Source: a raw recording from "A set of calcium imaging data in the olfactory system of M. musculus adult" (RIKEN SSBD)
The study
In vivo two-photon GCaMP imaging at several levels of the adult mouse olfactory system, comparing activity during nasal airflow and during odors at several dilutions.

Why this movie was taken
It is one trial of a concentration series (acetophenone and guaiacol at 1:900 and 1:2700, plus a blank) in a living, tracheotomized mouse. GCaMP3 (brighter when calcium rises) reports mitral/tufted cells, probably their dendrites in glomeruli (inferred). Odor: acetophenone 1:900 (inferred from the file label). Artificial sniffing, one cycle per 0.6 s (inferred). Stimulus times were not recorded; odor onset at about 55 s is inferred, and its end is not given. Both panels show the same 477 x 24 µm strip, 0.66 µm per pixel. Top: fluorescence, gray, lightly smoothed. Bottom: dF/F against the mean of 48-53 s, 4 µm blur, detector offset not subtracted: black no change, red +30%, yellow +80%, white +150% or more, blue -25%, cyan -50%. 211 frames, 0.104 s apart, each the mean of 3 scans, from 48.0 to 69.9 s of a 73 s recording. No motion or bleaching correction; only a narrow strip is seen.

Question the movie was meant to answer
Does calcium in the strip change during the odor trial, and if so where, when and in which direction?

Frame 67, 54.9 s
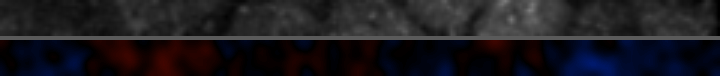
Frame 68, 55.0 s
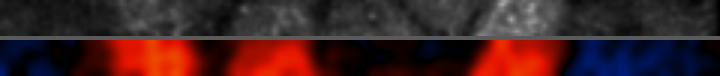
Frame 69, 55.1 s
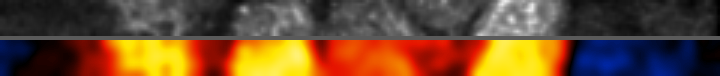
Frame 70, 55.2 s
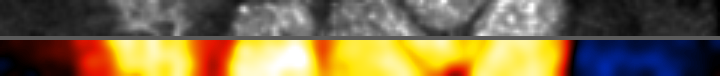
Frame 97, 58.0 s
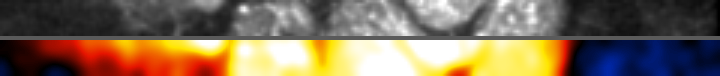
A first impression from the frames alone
Glomeruli that respond first drop out first, and the slowest to start last longest. Seen: the first zone leads at 55.0 s and falls first, to about 50% by 58.0 s. The second zone and brightest patch fall to about 25-30% by 59.7 s. The two late patches start about 0.1 s after the others and stay strong to about 61.2 s. The small rounded patch joins slowest, passing 100% only near 55.8 s, and persists to about 63 s. Onset rank and duration rank match across six neighbouring groups given one odor. Known: different receptors give different latency and adaptation. Inference: early groups may have sensitive receptors that soon adapt or saturate, while later groups have less sensitive or slowly unbinding receptors. Handover between glomeruli could keep odor represented while each one fades. The late patches match the others in size, so low affinity alone does not explain their delay.

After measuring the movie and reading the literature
Earliest odor-responding glomeruli fade first at strong odor
In one mouse smelling acetophenone for about six seconds, the three glomeruli that lit up first of five faded while the odor was apparently still on, two of them sooner at the higher dose, while the two later ones stayed lit until it stopped; guaiacol did not show this pattern.

The cause could not be tested: sensory input was not imaged, affinity was not measured, and each condition has one trial in one mouse.

What is seen is a split into two sets. During acetophenone at 1:900, three glomeruli (first zone, second zone, brightest patch) reach half-height at 55.05-55.12 s and then fade to half by 57.7-59.0 s. Two others reach it at 55.17-55.19 s and hold 86-94% of their response. These two are not intrinsically long-lasting: a suppressed field at the right rebounds at about 61.0-61.2 s, the probable end of the odor, and they decay just after. The contrast is between glomeruli that adapt and glomeruli that follow the stimulus. It holds in 2 of 2 acetophenone trials and 0 of 2 guaiacol trials.

The claimed match of ranks is not there. The brightest patch rises first but falls third. The small rounded patch, which strengthens the correlation, is a smooth blob at the strip's edge, perhaps a cell body. Without it, rho is 0.70 and 0.60, no better than chance for five groups.

The most useful test is dose. The second zone and brightest patch fall 1.2 and 1.7 s sooner at the higher dose, in every tile measured, though their first-sniff sizes are almost equal; the sustained patches move by 0.1 s or less. The first zone, the fastest fader, barely changes, so the dose effect is 2 of 3. In guaiacol the second zone responds weakly, late and without fading, so a fixed calcium clearance rate is unlikely there. The first zone's guaiacol signal may be spillover, and the brightest patch hardly responds, so that test is 1 of 3.

The likeliest account, inferred, is adaptation that grows with drive. The leftmost field speaks against a general rule: it is guaiacol's earliest and strongest responder, yet keeps 86% and falls last at 1:900. Receptor-odor specifics or slow guaiacol clearance must matter.

Display processing did not make the pattern: there is no black clipping, gamma changes half-fall by about 0.2 s or less, and drift is negligible. The averaging does limit onset order, since the differences are about a frame.

The nearest opened paper, PMC8059884, shows on these dendrites that higher concentration turns steady input into adapting input, in one example most in the most sensitive glomerulus, with calcium tracking glutamate. Bulb circuits contribute too (PMC8474650), so inhibition remains a rival. What is left as new is only the link between onset order and fading, in five glomeruli for one odor. The likely source paper could not be checked.

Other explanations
1. Calcium clearance or indicator kinetics set the order: unlikely for C and F (5%), whose fading changes with dose in the same dendrites; less well excluded for A. It may explain B.
2. Indicator saturation hides fading in D and E: unlikely (5%); they keep sniff modulation of 0.35-0.45.
3. Bulb inhibition ends the early responses: possible, 20% alone, about 40% as contributor. For: the right field is suppressed during odor, active neighbors persist, A dips to -0.13 and -0.16 afterwards. Against: published paired imaging finds calcium follows glutamate input (PMC8059884).
4. Slow receptor unbinding sets duration: no support for D and E, which end with the inferred offset. Guaiacol tails to 62-66 s could be slow odor clearance.
5. Rundown, carry-over or ordinary trial variation: not excluded with one trial per dose. D, E and A move by 0.1 s or less between trials, which makes 1.2-1.7 s hard to get by chance. If file number is trial order, carry-over would make the later 1:2700 trial fade faster; the opposite is seen.
6. Processing: could it have produced this? Black clipping is 0 in all odor trials, and keeping or inverting gamma moves half-falls by about 0.2 s or less. Detector offset changes dF/F size, not normalized timing. Averaging 3 scans and the 0.104 s step blur onset differences and could alter the order of near-ties, not 2-4 s differences in fall. The 48-69.9 s excerpt includes the whole response. Only a narrow strip is seen, so selection of five glomeruli is a limit. Drift at most about 0.3 px.

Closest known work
Nearest opened: PMC8059884 (passages), eNeuro 2021, glutamate imaging on mouse mitral/tufted dendrites. Same: steady inhalation-locked responses at low dose become highly adapting at higher dose; the Fig 5E caption says the most sensitive glomerulus adapts more at high concentration while others facilitate; patterns differ by glomerulus and odor; glutamate and calcium adaptation indices correlate (r 0.87-0.90). Differs: the passages read do not relate onset order to fading. What is left as new: only that link, in five glomeruli for one odor.

PMC6666444 (Lecoq et al. 2009, 'Peripheral adaptation codes for high odor concentration in glomeruli'): not openable; known by title and citation only.

PMC12236928 (passages opened): earlier glomeruli respond with larger amplitude, also in sensory axons; no fading link in passages read.

PMC8474650 (passages opened): bulb output adapts to repeated odors, heterogeneously, with a bulb contribution; no latency link in passages read.

PMC4585128 (search abstract only): habituation reflects reduced peripheral input.

PMC6768483 (passages opened): latency not set by amplitude alone.

PMC11908152 (passages opened): some output glomeruli respond less at higher dose, stated not to be rapid adaptation.

PMC7073388 (passages opened): latency and decay time measured in homologous glomeruli; no correlation of the two in passages read.

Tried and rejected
- Strict rank rule: rejected; F breaks it and rho without B is 0.70 / 0.60, not distinguishable from chance.
- Generalizing to guaiacol: half-fall rho -0.14 and 0.71. The late/early ratio gave 0.89 and 0.94 but is partly circular, because late risers are still rising in the early window; late/peak gave 0.20 and 0.09. Not used.
- First-sniff amplitude as predictor of fading: rho -0.83/-0.77 with B, -0.70/-0.60 without; too few groups and offset-dependent.
- 'A and C do not fade with guaiacol' from my first draft: narrowed to C, because A has no local peak in the guaiacol response.
- Early threshold crossings in weak regions are baseline sniff modulation, not latencies.
- Sniff phases are not comparable across movies; only within-movie differences were used.

